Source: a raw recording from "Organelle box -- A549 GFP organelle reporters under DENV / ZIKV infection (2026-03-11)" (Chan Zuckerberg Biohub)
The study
Live A549 human lung adenocarcinoma cells, each well carrying one GFP-tagged organelle marker, were imaged in 3D every 6 h on a spinning-disk confocal, in two uninfected wells, one Dengue-virus-infected well and one Zika-virus-infected well. The set allows organelle appearance to be compared across conditions.

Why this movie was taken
It is one of 18 uninfected control fields for this marker (wells A1 and B1; this is A1), to compare with 9 Dengue and 9 Zika fields. Left: GFP-tagged MAP1LC3B, a marker for autophagosomes, as a maximum projection that may not span the full cell depth; gamma 0.7, fixed contrast, brightest parts can saturate. Right: label-free phase, one plane, reconstructed from brightfield. Nuclear and membrane predictions are not shown. 0.353 µm per pixel. Only 4 frames, at 0, 6, 12 and 18 h after the first; cells can move, divide or detach unseen between them. Bleaching, drift and focus are uncorrected. Fields of one well may overlap and are not independent replicates. The field was not chosen for what it shows and may be uneventful.

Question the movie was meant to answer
Without virus, how is the MAP1LC3B signal distributed in the cells, and do it, cell shape or cell number change over 18 h?

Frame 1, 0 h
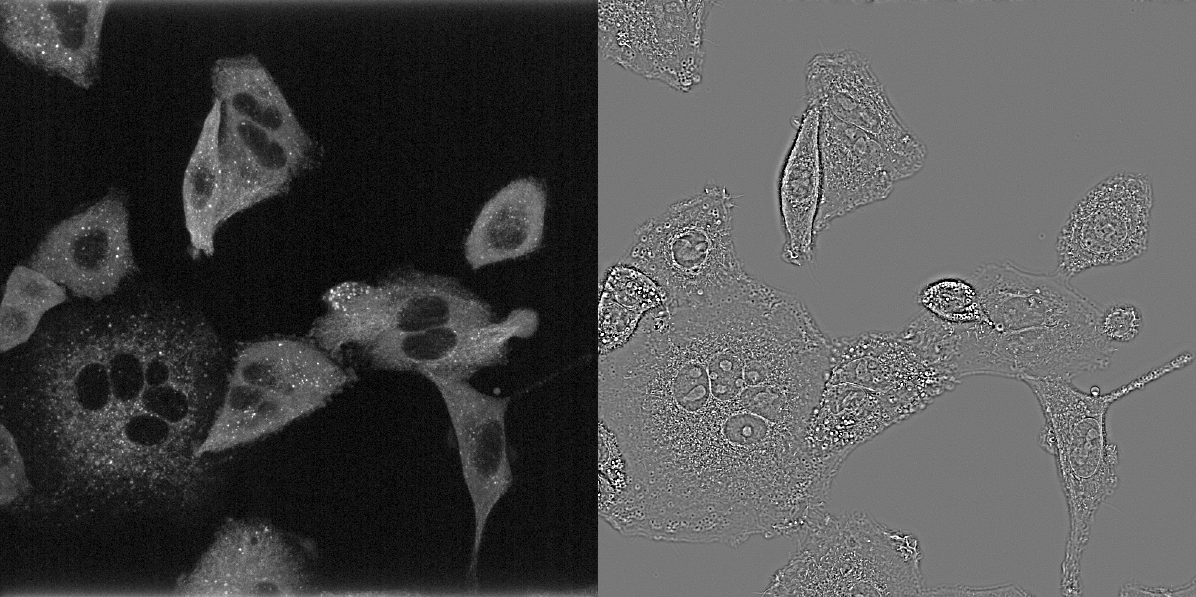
These A549 cells are running what looks like basal autophagy, with most GFP-MAP1LC3B free in the cytosol and a minority gathered in small puncta. From other work, LC3B is normally soluble (LC3-I) until it is conjugated to phosphatidylethanolamine (LC3-II) on growing phagophores. These close into autophagosomes and fuse with lysosomes, where acid dims GFP. Puncta therefore probably mark mostly autophagosomes before strong acidification, and a single count cannot separate faster formation from slower clearance. This uninfected field tests how stable that balance is without virus.

Most cells show smooth cytoplasmic signal, dimmer nuclei and scattered puncta, though puncta number differs between neighbours. The cells are sparse, and spread, polygonal ones sit beside a spindle-shaped cell with long processes. One giant, flat cell holds about five nuclei of unequal size, probably from failed cytokinesis or mitotic slippage, although fusion is possible. Its soluble signal is about a third of its neighbours', perhaps because it is thin or expresses little marker, so fine puncta stand out around its nuclei. At least three other places hold closely paired or lobed nuclei; each could be one binucleate cell or two tightly joined cells, because no membrane marker is shown. A small, compact, refractile cell against the central pair of nuclei carries dense bright puncta; it may be stressed or dying, so virus is not needed to produce such a cell.

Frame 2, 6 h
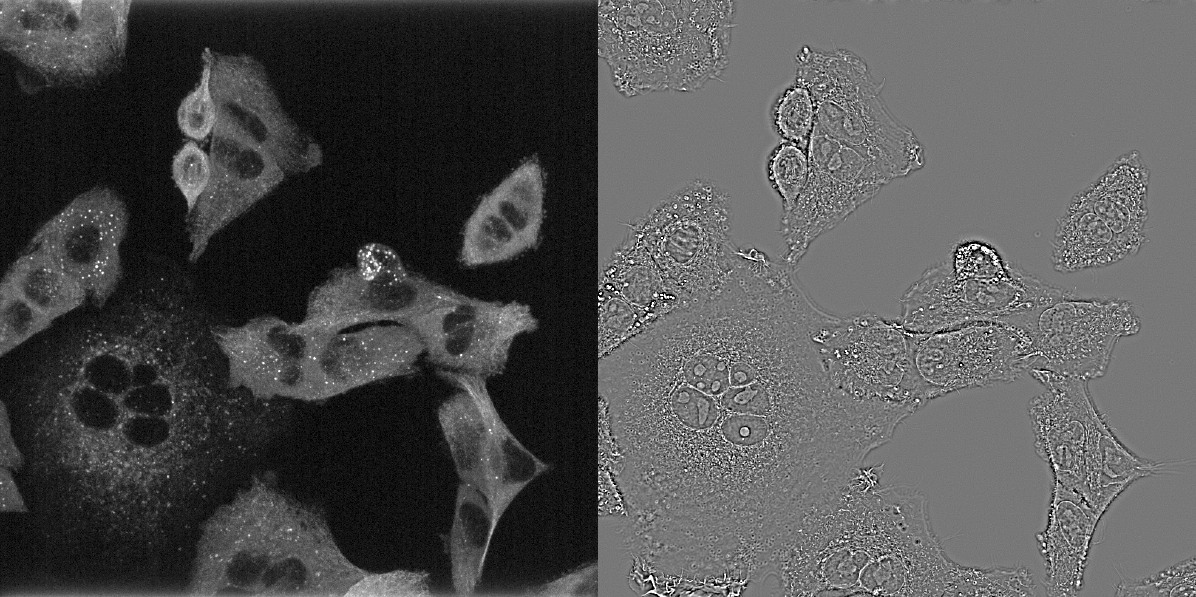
The population is proliferating and rearranging while autophagy looks basal: bright puncta keep the same average density, about 25 per 1,000 µm² of cell, within a mostly soluble GFP-MAP1LC3B pool. Single cells are less steady. The left-hand neighbour above the giant cell now holds about twice as many bright puncta as at 0 h, from faster formation, slower clearance or growth of existing dim puncta.

Beside the upper pair of nuclei, two small rounded cells, each with a nucleus, now sit end to end where one narrow cell lay, so that cell probably divided in the unseen 6 h. Their brighter diffuse signal may simply reflect rounded, thicker cytoplasm. The paired nuclei beside them now lie either side of a sharp step in marker level, so they more likely belong to two tightly joined cells than to one binucleate cell.

The isolated cell now has two nuclei face to face, each with its own outline and a strip of cytoplasm between them; division is likely, though no cell boundary is clear. The central cells have spread into a touching cluster, and the lower spindle cell's site holds about three nuclei, through division, migration or both.

The giant cell keeps its clustered nuclei and fine puncta. The compact cell remains crowded with puncta, so either its state lasts or similar cells recur. Stress or blocked autophagosome clearance is plausible, as is engulfment by its neighbour, but none is shown.

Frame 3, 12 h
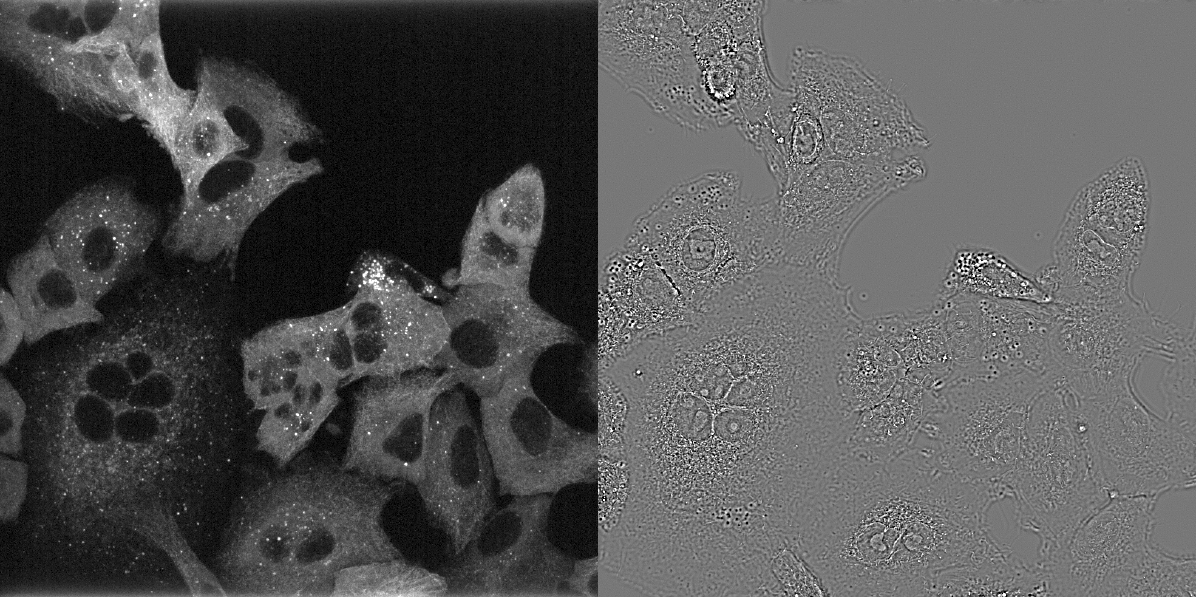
The A549 cells are joining into a more continuous sheet while basal autophagy persists: GFP-MAP1LC3B stays mostly diffuse, and bright puncta keep their average density of about 26 per 1,000 µm². Cells above the marker threshold have grown from about 40% to just over half of the field. More nuclei fill the central and lower right areas, but division and immigration cannot be separated. The isolated cell's site now holds two nuclei with a boundary between them, which fits completed division, and these cells carry more bright puncta than at 6 h. A bright, crowded group has meanwhile reached the upper pair, which now reads clearly as two joined cells, one dimmer and one richer in puncta. The rounded cells are gone; a flatter, small-nucleated cell overlapping that pair is probably one of them, respread after mitosis.

At the cluster's left end, about ten marker-poor compartments, mostly a few micrometres wide, lie where lobed or large nuclei were. They probably are micronuclei or fragmented nuclei after faulty mitosis, though vacuoles are possible, and the phase plane is too soft here to decide. A notch and a seam run between two groups of them, so two sister cells may share this state.

The compact cell, if the same one, has stretched along its neighbour, with a visible nucleus and dense puncta against weak soluble signal. Spreading argues against engulfment and completed death but leaves stress, high LC3 conjugation or slow clearance open. The giant cell still holds its nuclear cluster.

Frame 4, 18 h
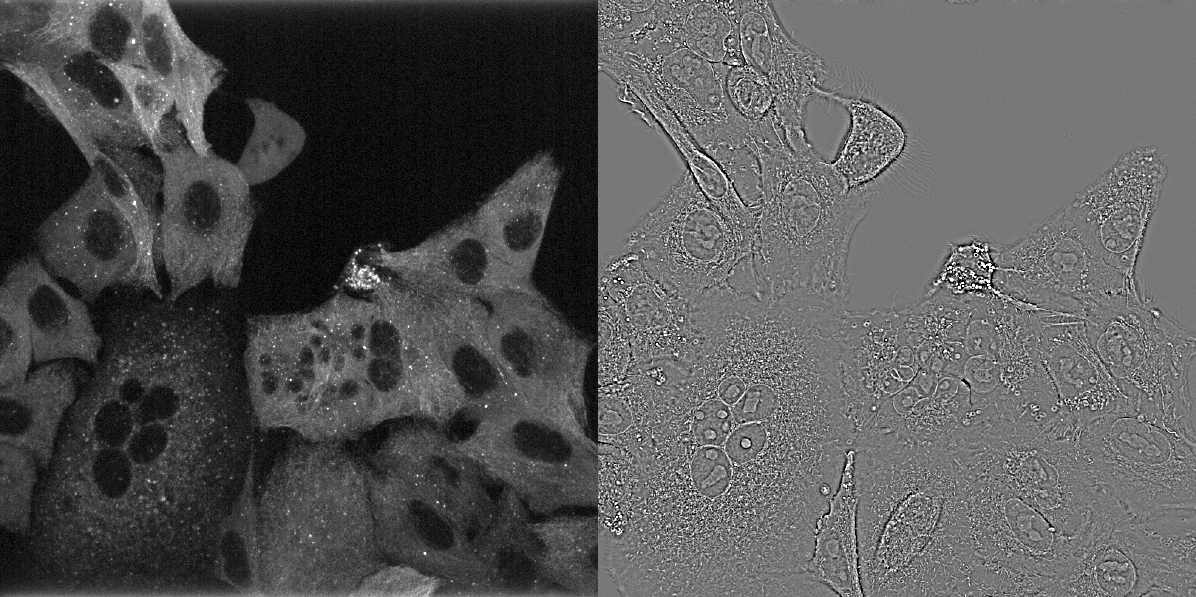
The uninfected A549 cells keep spreading into a tighter sheet, and their brightest GFP-MAP1LC3B puncta become sparser, falling by about a third to 17 per 1,000 µm² of cell, while the diffuse pool dims by only about a tenth. The left-hand neighbour above the giant cell drops from about 39 bright puncta to 17, and the two daughter-like cells at the cluster's upper right, now spread flat, also have fewer. Faster clearance, slower formation or different focal sampling could explain this. The giant cell's fine puncta hold nearly steady, so the loss is not uniform.

The upper group is reorganised, so its joined pair cannot be followed securely. A smooth cell with no detectable bright puncta now sits at its free edge. It has no nuclear shadow and is fringed by fine fibres, like retraction fibres. This suggests a cell rounding up in mitosis, after its nuclear envelope opened; in other cell lines LC3 puncta are reduced in early mitosis (PMC5129964). Chromosomes are unlabelled, so simple retraction remains possible.

The multi-compartment region stays attached. Many of its compartments have sharp rounded outlines around nucleolus-like bodies, which favours small nuclei over vacuoles, and a seam still runs between groups of them, so at least two neighbouring cells are probably affected. None shows immediate death. The giant cell keeps its five nuclei. The compact cell has contracted and become ragged, still dense with puncta, so stress or early dying is plausible.

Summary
GFP-MAP1LC3B reports autophagy as a balance: known from other work, soluble LC3 is conjugated onto forming autophagosomes and lost from view as these fuse with acidic lysosomes. Throughout, these uninfected A549 cells kept most marker diffuse in the cytoplasm, with dim nuclei and scattered puncta, consistent with basal autophagy. Single cells varied about twofold in bright puncta, and the field average held until 12 h, then fell by about a third at 18 h.

The population meanwhile grew and closed up. By 6 h, two small rounded cells had replaced one narrow cell, probably after division. The isolated cell had two nuclei at 6 h, a boundary between them at 12 h, and two spread cells in its place at 18 h. The central cells formed a cluster by 6 h and a more continuous sheet by 12–18 h. At 18 h a smooth, puncta-free cell without a nuclear shadow was probably in mitosis.

One giant cell kept about five nuclei throughout. A cluster region, probably two or more neighbouring cells, contained many small compartments at 12 and 18 h. A compact, puncta-dense cell persisted, probably the same one, becoming ragged by 18 h.

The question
The movie answers this partly. All four frames show mostly diffuse cytoplasmic signal with variable puncta. Bright puncta numbered about 26, 25, 26 and 17 per 1,000 µm² of cell at 0, 6, 12 and 18 h, leaving out the giant and compact cells, while median signal fell only about a tenth. Three other uninfected fields showed no such fall at 18 h, so it is not a general time effect; focus and changing cell mix remain possible. Shape changed: isolated polygonal and spindle cells became broader, contacting cells, while rounded cells appeared transiently. Cells above the marker threshold grew from about 31% to 62% of the field, and visible cell number rose, by eye, from about fifteen to about thirty, by division, immigration or both. Neither autophagic flux nor division rate can be measured from these 6 h intervals, and one field cannot represent the well.

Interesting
1. The cluster's many small, marker-poor compartments suggest multiple small nuclei after faulty mitosis. I am fairly confident, since at 18 h many have sharp outlines and nucleolus-like bodies, but DNA is unlabelled. A seam between groups suggests sister cells of one abnormal division. Imaging every few minutes with a DNA dye, a lamin marker and a membrane marker would test this.

2. The giant cell carries fine, widespread puncta against soluble signal about a third of its neighbours' at 0 h. Its multinucleation is clear; altered autophagy is only a guess, because thinness and low expression could explain the contrast. Measuring puncta per cell volume with and without bafilomycin, across many multinucleate cells, would test it.

3. Fewer bright puncta at 18 h could mean that autophagosome formation falls, or clearance speeds up, as cells make contact; crowding impairs autophagosome formation in contact-inhibited cells (PMC6063886). My confidence is low, because other uninfected fields filled to about 70% without such a fall at 18 h. Plating cells at several densities, with bafilomycin and a tandem mCherry-GFP-LC3 reporter, would separate formation from clearance and density from elapsed time.

